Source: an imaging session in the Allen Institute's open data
# Three beats for every flash: inhibitory neurons in the visual cortex of a mouse that sat still

A grating flashed every three quarters of a second might be expected to raise one wave of activity each time. In this mouse, the inhibitory neurons of primary visual cortex produced three. They rose and fell together about four times a second, and one of the three beats came in the middle of the blank interval, when nothing on the screen was changing. That extra beat faded when the animal ran, fidgeted or licked in vain, yet persisted while it drank.

About one cell in nine, mostly deep, instead followed the grating with a single wave. When the flashes ended after an hour, most other cells surged, lifting the population as much as running did, although the wheel stayed still. That single event hints that a repeated stimulus drives a small part of the inhibitory network while restraining the larger part.

## The circuit and the experiment

Cortical inhibition comes from several families of neurons. Parvalbumin cells inhibit the cell bodies of excitatory neurons. Somatostatin cells inhibit dendrites, and also most other inhibitory cells. VIP cells mainly inhibit somatostatin cells, and Lamp5 cells, common near the surface, supply slow, diffuse inhibition. Here all inhibitory families were targeted with the fast calcium indicator jGCaMP8s, so they could be watched together but not told apart. Every family name given to a cell below is a guess.

The recording holds 839 cell bodies from one male mouse, six and a half months old. They lay in eight planes from 42 to 316 µm deep, roughly layer 1 to the bottom of layer 2/3, in a column 400 µm wide. Each plane was imaged 9.5 times a second. Activity is the percentage change in fluorescence from baseline (ΔF/F), and differences are given in percentage points.

The mouse was at an early stage of learning a change-detection task. A stationary grating appeared for 250 ms, followed by 500 ms of blank screen, 4,801 times. On 298 occasions it turned by 90°, and a prompt lick earned water; 21 of these changes brought free water. In the first 20 minutes the mouse licked at 54% of changes, against 20% of comparable unchanged flashes. In the last 20 minutes it earned water on only 4 of 112 changes. It ran for about 70 seconds in the entire hour. For about half the flashes it was still, meaning that it neither licked nor moved the wheel appreciably.

## 1. The resting network rings at four cycles a second

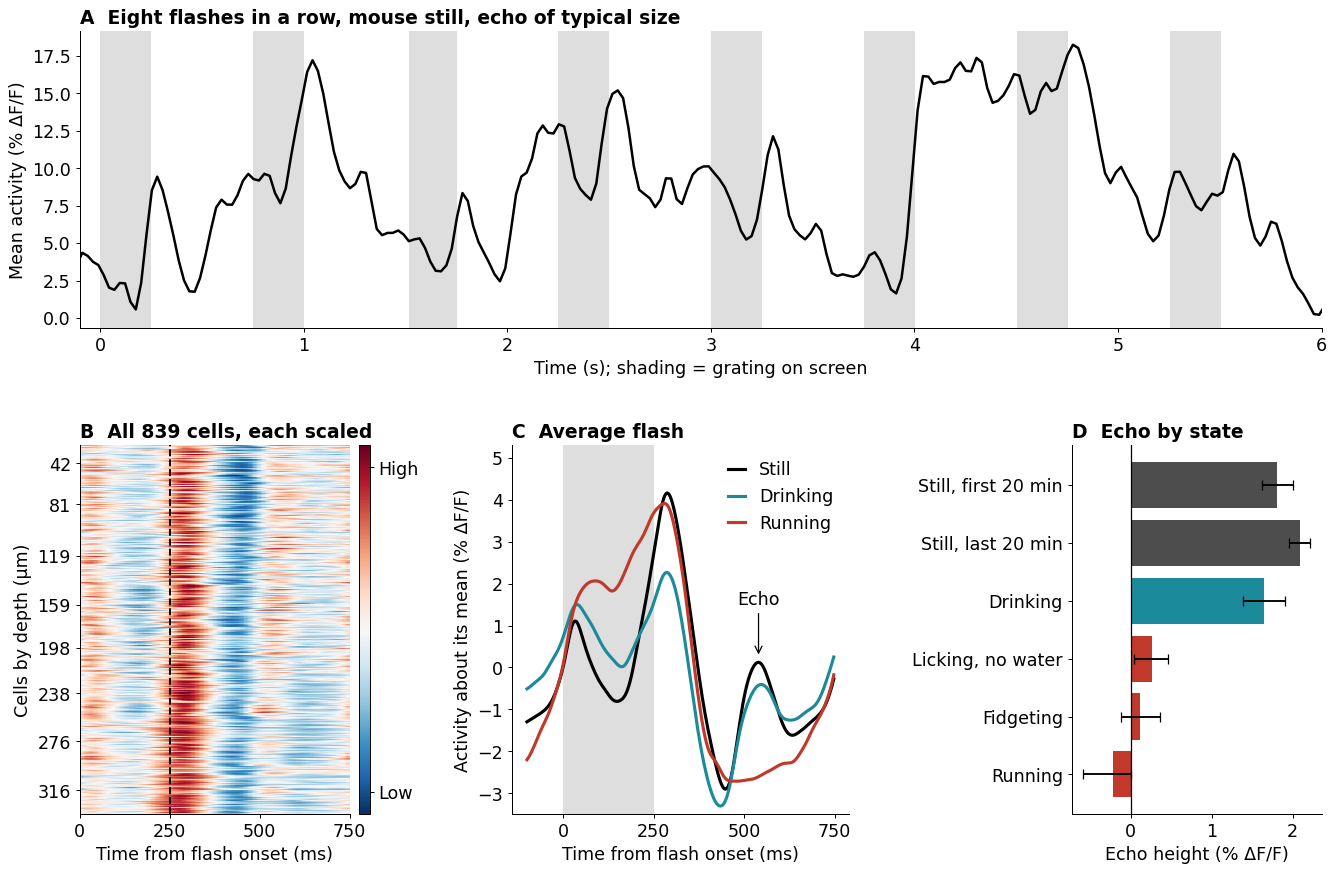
When the mouse was still, the population peaked about 30, 285 and 535 ms after each flash began (panels A to C), though all three times may read 20 to 30 ms early. The whole swing spanned 7 points. The third peak, here called the echo, stood 2.0 points above the troughs on either side. It was no product of averaging: activity bulged upward at that moment on 85% of 1,884 individual flashes, where chance would give half.

Most cells took part. In 88% the 4 Hz component was stronger than chance, and 86% kept within 25 ms of a common phase. The mesh of inhibitory axons and dendrites around the cells, the neuropil, rang too and adds to their signal. Subtracting all of it still left about 70% of cells on each count. The echo was largest between 159 and 238 µm, at about 3 points in the median cell, against 1.3 points in the top two planes.

The first two beats were partly responses to the grating's appearance and disappearance. Each began as a slow rise before the screen changed, ended in a quick kick just afterwards, and gave way to a trough. The display supplied a natural test, because some flashes began or ended 17 ms late. A late start delayed the first peak by 16 ms, and a late end delayed the second by 15 ms.

A late end also delayed the echo, by 23 ms (95% interval 18 to 29), whereas a late start moved it by only 5. The echo is therefore timed mainly from the grating's disappearance, which it follows by nearly 300 ms. On the blank screen before and after the task, neuropil fluctuations near 4 Hz were only about a third as large, although the mouse may have been more aroused then.

Other work has found visually evoked 3 to 5 Hz oscillations in mouse visual cortex (Einstein and colleagues, 2017). They have been tied to the loop between thalamus and cortex (Nestvogel and McCormick, 2022), and familiar stimuli evoke them especially well (Gao and colleagues, 2021). A plausible mechanism here is that each stimulus edge starts a cycle of excitation, silence and rebound in that loop or within cortex. The task would suit such a resonance, since the flash lasts one cycle and the blank two. Only one flash rate was used, so the circuit's own preferred frequency remains unknown.

## 2. Running and fidgeting remove the echo, but drinking does not

During running, the three beats merged into one broad response that lasted as long as the grating (panel C). The echo fell from 2.0 points to −0.2. Far smaller movements were nearly as effective: the echo measured 0.1 points while the mouse fidgeted on the wheel and 0.3 while it licked without reward (panel D). Even slight tremors of the wheel cut it to 1.2.

Drinking was the exception. In the seconds after water arrived, the mouse licked twice as often as in unrewarded bouts and often jostled the wheel, yet the echo stood at 1.6 points and appeared on 85% of 213 flashes. Movement as such therefore does not abolish it.

Nor was the ringing simply a sign of a bored animal. During still moments the echo was 1.8 points in the first 20 minutes, when the mouse was working, and 2.1 in the last 20, when it had almost stopped. Its size just before a change did not predict whether the mouse would respond. Its timing did drift: by the last 20 minutes it came 27 ms later, while the other two beats had moved by 5 ms or less.

One guess is that the arousal accompanying running and fidgeting depolarises thalamic and cortical cells and prevents rebound firing, while drinking is a calmer state. In some earlier recordings such oscillations persisted even in aroused or moving mice (discussed by Gao and colleagues, 2021).

## 3. A deep minority follows the grating and opposes the superficial cells

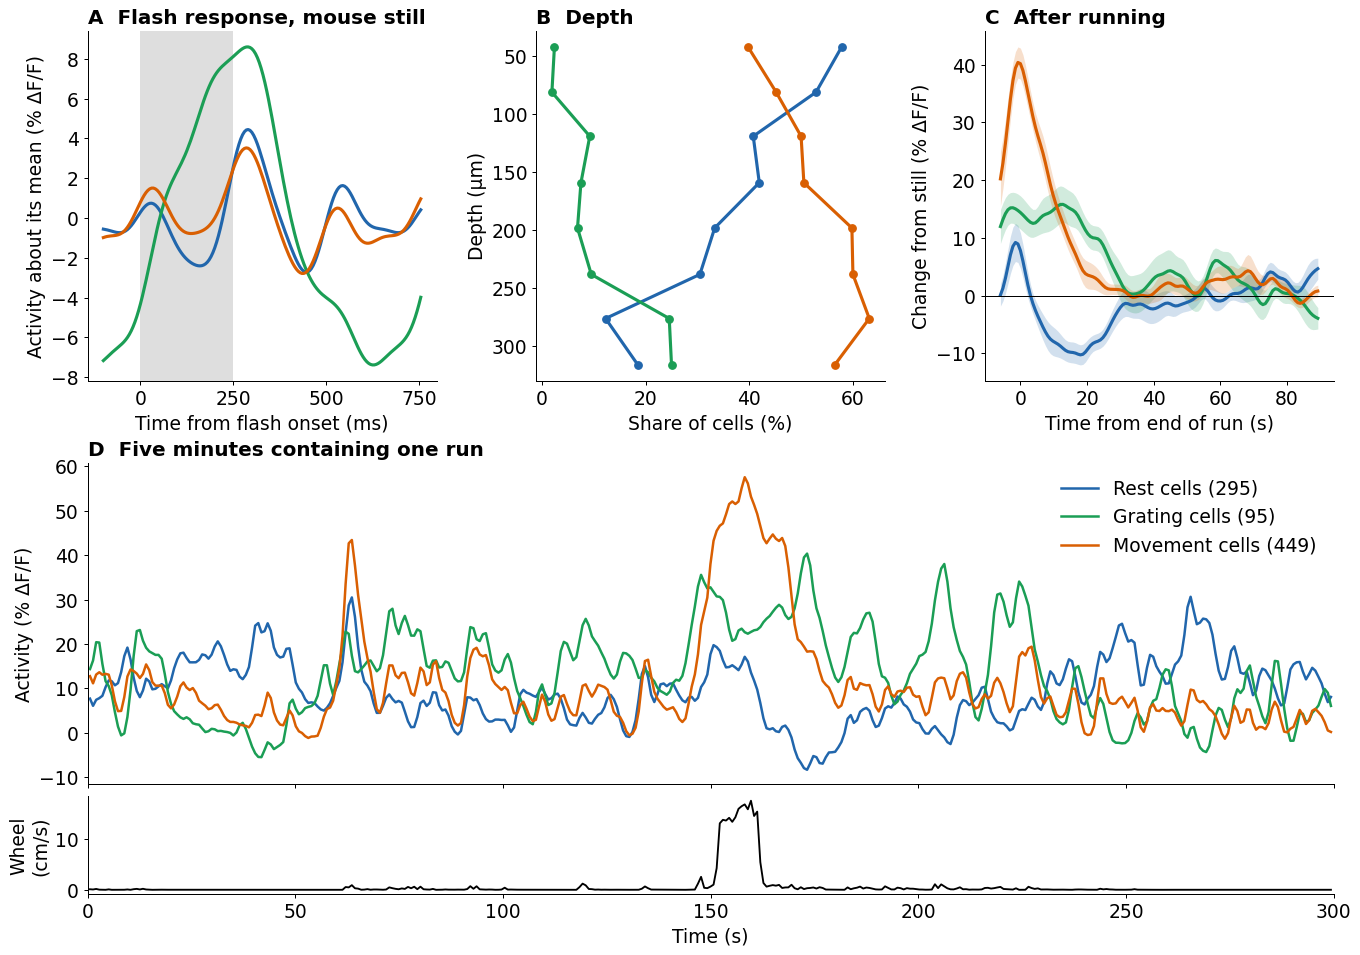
The cells' slower fluctuations sorted them into three broad groups, named here for their behaviour. Movement cells (449) were common at every depth and dominated during running. Rest cells (295) had the clearest echo and were most active when the ringing was strong. They made up 55% of cells in the top two planes but 15% in the bottom two (panel B).

The 95 grating cells climbed throughout each flash to a single peak, with a swing of 16 points, about twice that of other cells. They had essentially no echo (panel A). They made up 2% of cells in the top two planes and 25% in the bottom two.

Grating cells and rest cells behaved like the ends of a seesaw, tipping over seconds to tens of seconds (panel D). While the mouse was still, their mean activities had a correlation of −0.54. The opposition held, at about −0.6 and −0.3, when the groups were defined in one half of the session and tested in the other. The ringing tracked this balance, strengthening with rest cells (correlation about 0.5) and weakening with grating cells (about −0.5). A resting mouse therefore passes through quite different inhibitory states.

The groups are regions of a continuum: separate halves of the session gave the same assignment to 84% of cells, though one sorting managed only 58%. The opposition is also largely hidden until the glow shared with the neuropil is removed, except among the brightest cells, where it shows directly (−0.29).

In molecularly identified neurons, somatostatin cells respond strongly to large gratings, and most VIP cells are activated by running. Some parvalbumin, somatostatin and Lamp5 subtypes are most active during synchronised rest (Bugeon and colleagues, 2022). A reasonable guess is that the grating cells are largely somatostatin cells, and that the rest cells include Lamp5 cells above and parvalbumin cells below. The large movement group probably mixes several families. The seesaw could reflect direct inhibition by the grating cells, or opposite responses to one arousal signal.

## 4. Running recruits most cells and leaves a half-minute wake

The mouse ran in nine brief episodes, one of them in two parts, at a median of 10 cm/s. Running raised activity in 73% of cells and lowered it in 4%. The median cell gained 19 points, and one in six gained more than 50. Each cell's gain was a stable trait, correlating at 0.94 between alternate episodes. The median gain was 34 points in movement cells, 13 in grating cells and only 4 in rest cells. Travel was not required: mere fidgeting raised movement cells by about 20 points.

The groups also parted after the run was over (panel C). Movement cells lost most of their gain within about 15 seconds. Grating cells stayed high, averaging 11 points above their resting level from 10 to 30 seconds after the run. Rest cells, which running itself had barely raised, now sank 8 points below theirs. Both after-effects appeared in eight of the nine episodes. The echo also returned gradually, regaining about three quarters of its size in that period and its full size after about 45 seconds.

One explanation is that running delivers two signals. A fast, widespread excitation ends with the movement, while a slower arousal signal keeps the grating cells active. Once the excitation is gone, their inhibition of the rest cells is unmasked. This is a hypothesis, and small movements that continued after some runs may contribute.

## 5. When the flashes stopped, the network rose as much as during running

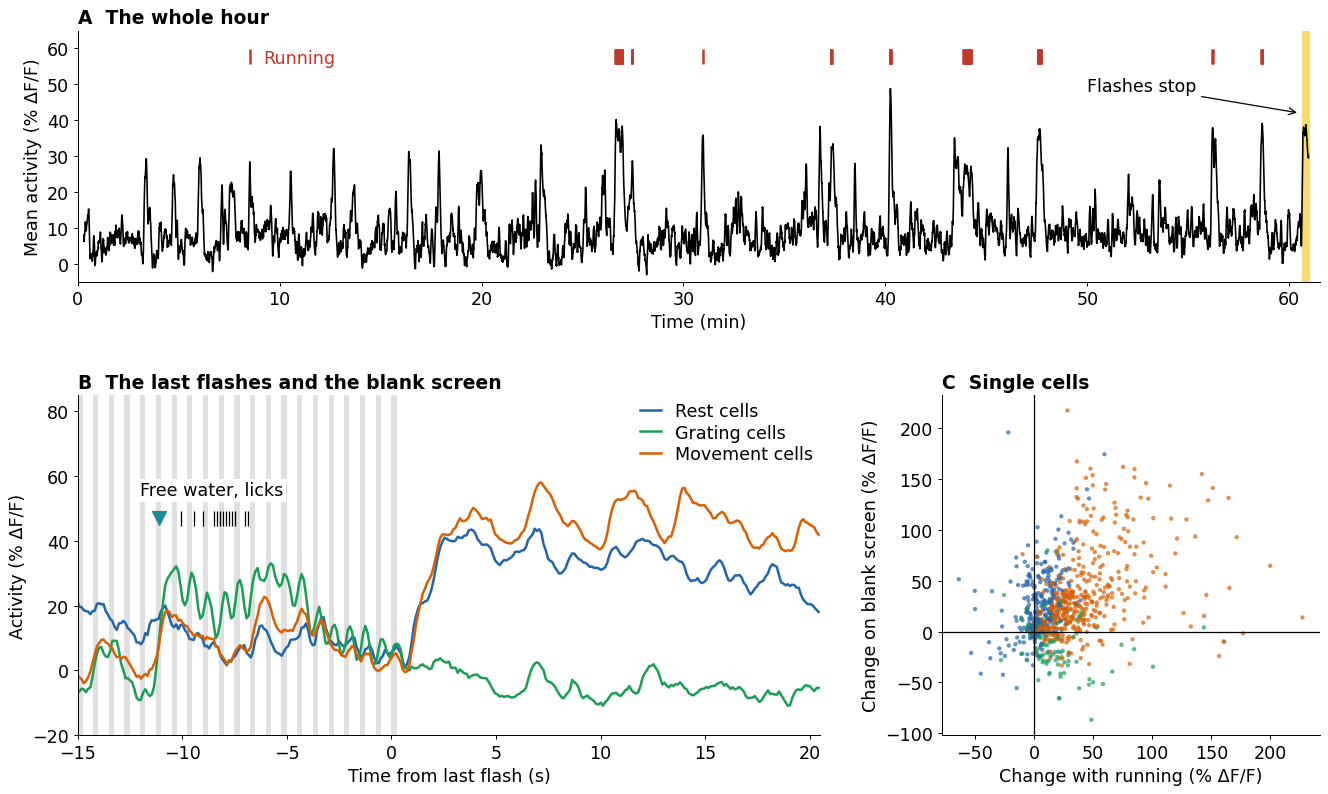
After the last flash, imaging continued for 20 seconds. The mouse neither licked nor turned the wheel. Yet the population rose by 27 points, matching the 26 it gained during running (panel A). The rise began about when the next flash was due, reached half its height 1.7 seconds after the last flash, and largely persisted until imaging ended (panel B). No other still stretch of the session produced a rise of more than 11 points. Free water had arrived 11 seconds before the last flash, but no such surge followed the other 20 free drops.

In all, 54% of cells rose beyond their normal range of fluctuation and 6% fell below it. The median movement cell gained 27 points and the median rest cell 18, a surge visible in the uncorrected fluorescence too. Grating cells did not join in: three quarters declined once the brightening neuropil was subtracted. The surge was not a replay of running, since it strongly recruited rest cells, and the two effects were only loosely related across cells (rank correlation 0.36; panel C).

The blank screen before the first flash offers a partial repeat, although the mouse was licking then. There, 76% of movement cells were more active than during the flashes that followed, and 74% of grating cells were less active. The cell-by-cell pattern resembled that at the end (correlation 0.59). But the overall difference was only 5 points, and rest cells did not share in it.

VIP cells in this task are known to be suppressed by familiar images and to ramp up when an expected image is omitted (Garrett and colleagues, 2020). Here the surge involved about half of all the inhibitory cells, probably too many to be VIP cells alone. The flashes may hold much of the network down, perhaps through the grating cells. However, the ending happened only once, and the weaker effect at the start suggests that surprise or arousal supplied part of the surge.

## 6. The response to a change mostly reflects what the mouse does

When the grating turned and the mouse licked for its water, the population rose 7.7 points above its level on the preceding flashes. When the grating turned and the mouse stayed still, it rose only 1.8 points, with a reliable increase in 34% of cells. Even this shrank to 0.8 points on the trials with the least wheel tremor.

A lick at an unchanged grating, which earned nothing, brought 5.3 points. The response to a detected change was therefore close to the sum of a small visual part and a larger part tied to action. Unrewarded bouts of licking recruited 90% of cells, starting about 0.4 seconds before the tongue touched the spout. That lead suggests a signal of preparation or arousal, although early face and body movements could also produce it.

The mouse's failures did not come from a loss of visual information in these cells. Most were weakly tuned: in the median cell, the two orientations differed by a sixth of a standard deviation of its responses. Together, though, they identified the orientation on 99% of held-out flashes, and did so just as well in the last 20 minutes. On the change flash itself, with calcium lingering from the old grating, accuracy was 85% when the mouse licked and 84% when it sat still. Grating cells carried the most information, reaching 97% on their own, against 85 to 87% for equal numbers from the other groups. The lapse in performance probably lay downstream, in motivation or in linking the change to a lick.

## 7. Fluctuations spread across the column, while visual preferences form patches

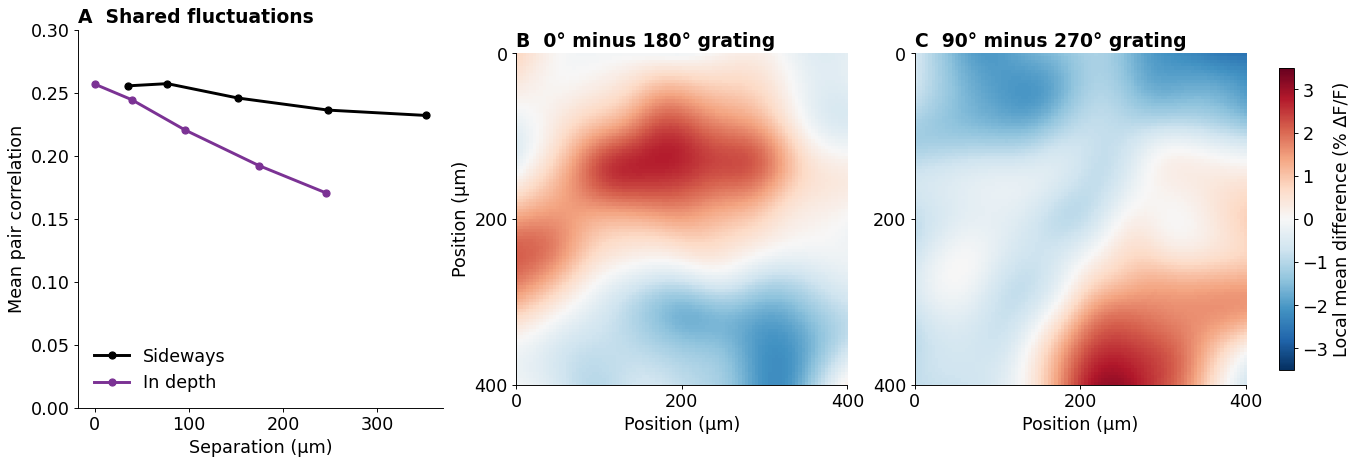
With the average stimulus responses set aside, pairs of cells still fluctuated together, with a mean correlation of 0.21, or 0.13 in still moments alone. One common signal accounted for 27% of the variation and moved 96% of cells in the same direction. Wheel movement and licking predicted about half of that signal.

Sideways distance hardly mattered (panel A). The correlation was 0.26 for neighbours within 50 µm and 0.23 for cells more than 300 µm apart. Depth mattered more, with the correlation falling to 0.17 across 250 µm, as expected if the mixture of cell types changes with depth. Group mattered most. Members of one group more than 300 µm apart correlated at 0.31, while close neighbours from different groups correlated at 0.13. These cells seem to share widespread inputs, to which each may respond according to its type.

Vision left a more local mark. Each orientation came in two versions, rotated by 180°, which presumably shifts the light and dark bars. The task treated the two as the same, but the cells did not. Some 35% of cells distinguished one pair and 40% the other. The population told the versions apart on 97% and over 99% of held-out flashes.

These preferences formed weak patches roughly 100 to 300 µm across (panels B and C). Similar patches appeared in the upper and lower four planes, whose maps correlated at 0.67 and 0.43 for the two pairs. The patches were a bias on a varied population, since a cell's preference correlated only about 0.2 with its neighbours' average. They are probably the imprint of the bars on the cortical map of visual space, inherited as each inhibitory cell pools nearby excitatory input.

## What remains open

These results come from one hour in one mouse, without measurements of pupil size, thalamus or excitatory cells. They cannot show whether training created the ringing. They do make two testable predictions. The deep cells that follow the grating without an echo should prove to be mostly somatostatin cells. And if the ringing is a resonance, it should weaken when the flash and the blank no longer last whole multiples of a quarter of a second.

